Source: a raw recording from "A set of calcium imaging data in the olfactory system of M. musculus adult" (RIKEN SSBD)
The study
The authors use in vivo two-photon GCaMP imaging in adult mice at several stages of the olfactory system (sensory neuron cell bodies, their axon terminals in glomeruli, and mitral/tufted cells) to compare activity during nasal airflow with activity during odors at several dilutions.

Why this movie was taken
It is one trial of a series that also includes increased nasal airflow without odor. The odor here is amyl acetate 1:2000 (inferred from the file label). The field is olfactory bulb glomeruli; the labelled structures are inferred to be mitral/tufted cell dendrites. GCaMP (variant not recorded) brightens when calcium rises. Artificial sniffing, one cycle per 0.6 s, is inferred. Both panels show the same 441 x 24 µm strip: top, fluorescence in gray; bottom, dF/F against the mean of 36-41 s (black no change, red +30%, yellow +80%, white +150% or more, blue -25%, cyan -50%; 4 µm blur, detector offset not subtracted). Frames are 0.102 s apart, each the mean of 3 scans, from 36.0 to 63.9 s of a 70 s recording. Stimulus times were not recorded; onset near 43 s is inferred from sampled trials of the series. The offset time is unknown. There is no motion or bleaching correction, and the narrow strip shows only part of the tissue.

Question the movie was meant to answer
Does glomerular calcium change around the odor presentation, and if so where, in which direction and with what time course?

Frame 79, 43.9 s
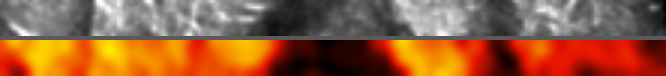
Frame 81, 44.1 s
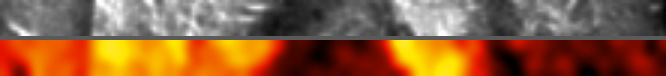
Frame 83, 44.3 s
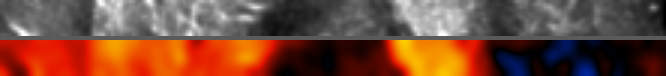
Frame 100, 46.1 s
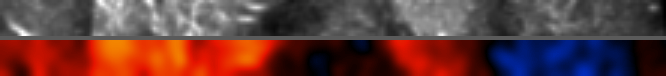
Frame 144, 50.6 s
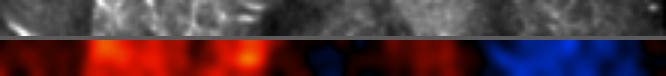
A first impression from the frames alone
One-inhalation excitation, then about 12 s of suppression in the same dendrites. Seen: the kymograph shows a single excitatory pulse of about 0.9 s, then values below the pre-odor mean from about 44.4 s until about 56.2 s. The next inhalation re-excites the textured neuropil near 44.1 s, while this patch keeps falling. Known: glomerular inhibition, presynaptic inhibition and reduced sensory release can each truncate mitral/tufted responses. Inference: the first inhalation may trigger a latch-like change in drive or inhibition that persists while odor is present. Another possibility is that fast excitatory and slower inhibitory odor effects act on the same receptor neurons. In the earlier companion-trial comparison, airflow alone gave a later slide into suppression, so the odor may speed the switch.

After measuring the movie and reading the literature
One sniff of excitation, then 12 seconds below baseline
In one of five regions of a mouse smell-processing area, during one presentation of amyl acetate, calcium rose for about one sniff and then stayed about a quarter below its starting level for 11-12 seconds, although a weaker sniff rhythm continued.

The main tests are missing: this is one odor trial of one glomerulus, with no odor replicate, stimulus record, input recording, drug or reference dye. What follows is a confirmed observation with an untested cause.

Glomeruli in this strip pulse with each artificial sniff before odor. At the presumed onset the right-hand one rises about 85%, peaks at 43.65 s and crosses baseline at 44.36 s. Its cycle-averaged signal then stays below -10% until 56.2 s. The reversal occupies 7 of 33 columns, all contiguous, although 29 of 33 columns are excited at onset. Of five regions measured, only this one reverses strongly. Baseline window and plausible detector offsets change the size, not the sign. Averaging three scans per frame cannot make an 11-12 s change, though it blurs onset.

Two findings count against the first reader's wording. First, the glomerulus does not become deaf to sniffing: the 0.6 s rhythm persists at 0.050 against 0.081 before. Some of it may be scattered light, since the adjacent gap carries a rhythm too. A maintained change of drive suffices; nothing here requires a latch. Second, 'same dendrites' is not shown, because every pixel mixes fine processes.

One measurement counted against a neural origin: fine contrast in the patch fell from 0.208 to 0.181, as defocus might cause. But the left glomerulus and a small spot kept their contrast, blurring leaves mean brightness unchanged, and patch contrast follows brightness in both trials. Local axial movement or blood-volume change is unlikely, not excluded.

In the single airflow-only movie, the same glomerulus also rises and then falls below baseline, but over about three sniffs, less deeply during stimulation, and without recovery. So the sign reversal is not unique to odor; the fast one-sniff form is, in 1 odor against 1 airflow trial. The recovery difference (+0.03 against -0.29) could reflect odor, unmatched flow or trial drift.

Mechanism is open. Indicator decay can account for the speed of the fall. Published evidence supports both reduced input and circuit inhibition.

The nearest opened paper, PMC8059884, already reports biphasic glomerular signals: 26 of 748 pairs, in glutamate, with 2 s odors. What remains new is one long calcium example with a same-field airflow trial. The source paper was unreadable and may plot it. I call this a new case of a known kind.

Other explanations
Causes 1-3 can combine; the numbers are my judgment, not measured.
1. Less receptor-neuron drive: adaptation or odor inhibition of the same receptors (0.35). For: the baseline is airflow-driven; MT suppression often accompanies reduced glutamate in PMC8059884. Against: no input recording; the first-sniff rise needs a separate faster effect.
2. Lateral or local inhibition in the bulb (0.35). For: neighbors are strongly excited at onset; in PMC8578712 suppression survived GABA-B block and was abolished by APV+NBQX. Against: no manipulation here; PMC8059884 rarely found suppressed calcium where glutamate was excitatory.
3. Flow step with adaptation alone (0.15). For: the airflow-only trial also reverses. Against: slower, shallower during the stimulus, and no recovery. Whether odor trials include a flow step is unknown.
4. Focus, blood-volume or optical dimming (0.10). For: contrast falls; dimming would reduce the rhythm in proportion. Against: contrast kept in left glomerulus and spot, blurring leaves mean unchanged, reversal within 1 s, confined to 7 of 33 columns.
5. A true latch (0.05). Against: the rhythm persists and the state ends near the presumed offset, so continuing input suffices.
Mixed excited and suppressed cells are compatible with 1-3: block-wise excitation and suppression are uncorrelated (r -0.04). Absolute gain and loss maps correlate (r 0.61), but each mainly follows baseline brightness (0.82, 0.90), so this does not show shared cells.

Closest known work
NEAREST: PMC8059884 (opened). Same: imaging of MT dendrites in mouse glomeruli; adapting, suppressive and biphasic signals over successive inhalations; transient rises right after odor onset. Biphasic glutamate responses in 26 of 748 significant glomerulus-odor pairs (3.5%), 2 s odor. Differs: that count is glutamate, not calcium; presentations 2-4 s; no airflow-only counterpart in passages read. LEFT AS NEW: one example in calcium with about one excitatory sniff, an 11-12 s suppression with rhythm kept, and a same-field airflow trial.
PMC8578712 (opened): suppressive MT GCaMP6f signals resist GABA-B block and vanish with APV+NBQX. Differs: this one-sniff sequence not described in passages read.
PMC6597857 (opened): artificial inhalation; suppression rare, sometimes with clean air. Differs: responses to single slow inhalations.
PMC11908152 (opened): excitation and suppression across concentrations, not sniff sequence.
PMC12236928 (opened): early glomeruli suppress later ones, within a sniff.
PMC3610170 (opened): less close.
PMC3027679, PMC7335155, PMC4585128: abstract openings only, not opened; nasal flow, receptor antagonism, peripheral habituation.

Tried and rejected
- In-plane motion and repeated frames: not the cause. General bleaching: the patch recovers.
- Defocus: patch contrast fell, but controls argue against it; not fully excluded.
- Loss of rhythm: rejected, it persists.
- Rhythm phase: unchanged in this patch (0.397 to 0.389 s), but in the airflow trial it moves from 0.458 to 0.528 s, and the mid-bright region advances 0.383 to 0.294 s in the odor trial; not pursued.
- Bleed-through: the adjacent gap at 472-492 px also carries a rhythm (0.039), so some of the patch's rhythm may be scattered or out-of-focus light.
- Deconvolved switch time: depends on assumed decay. Rebound: +0.16 in one cycle, pre SD 0.10, not convincing.
- Averaging or display: each frame averages 3 scans (0.1 s), too short to create an 11-12 s change; it can blur onset. The excerpt ends at 63.9 s of 70 s and the strip is 24 µm tall, so later recovery and the rest of the glomerulus are unseen. The 36-41 s baseline choice does not create the sign. The offset affects amplitudes.

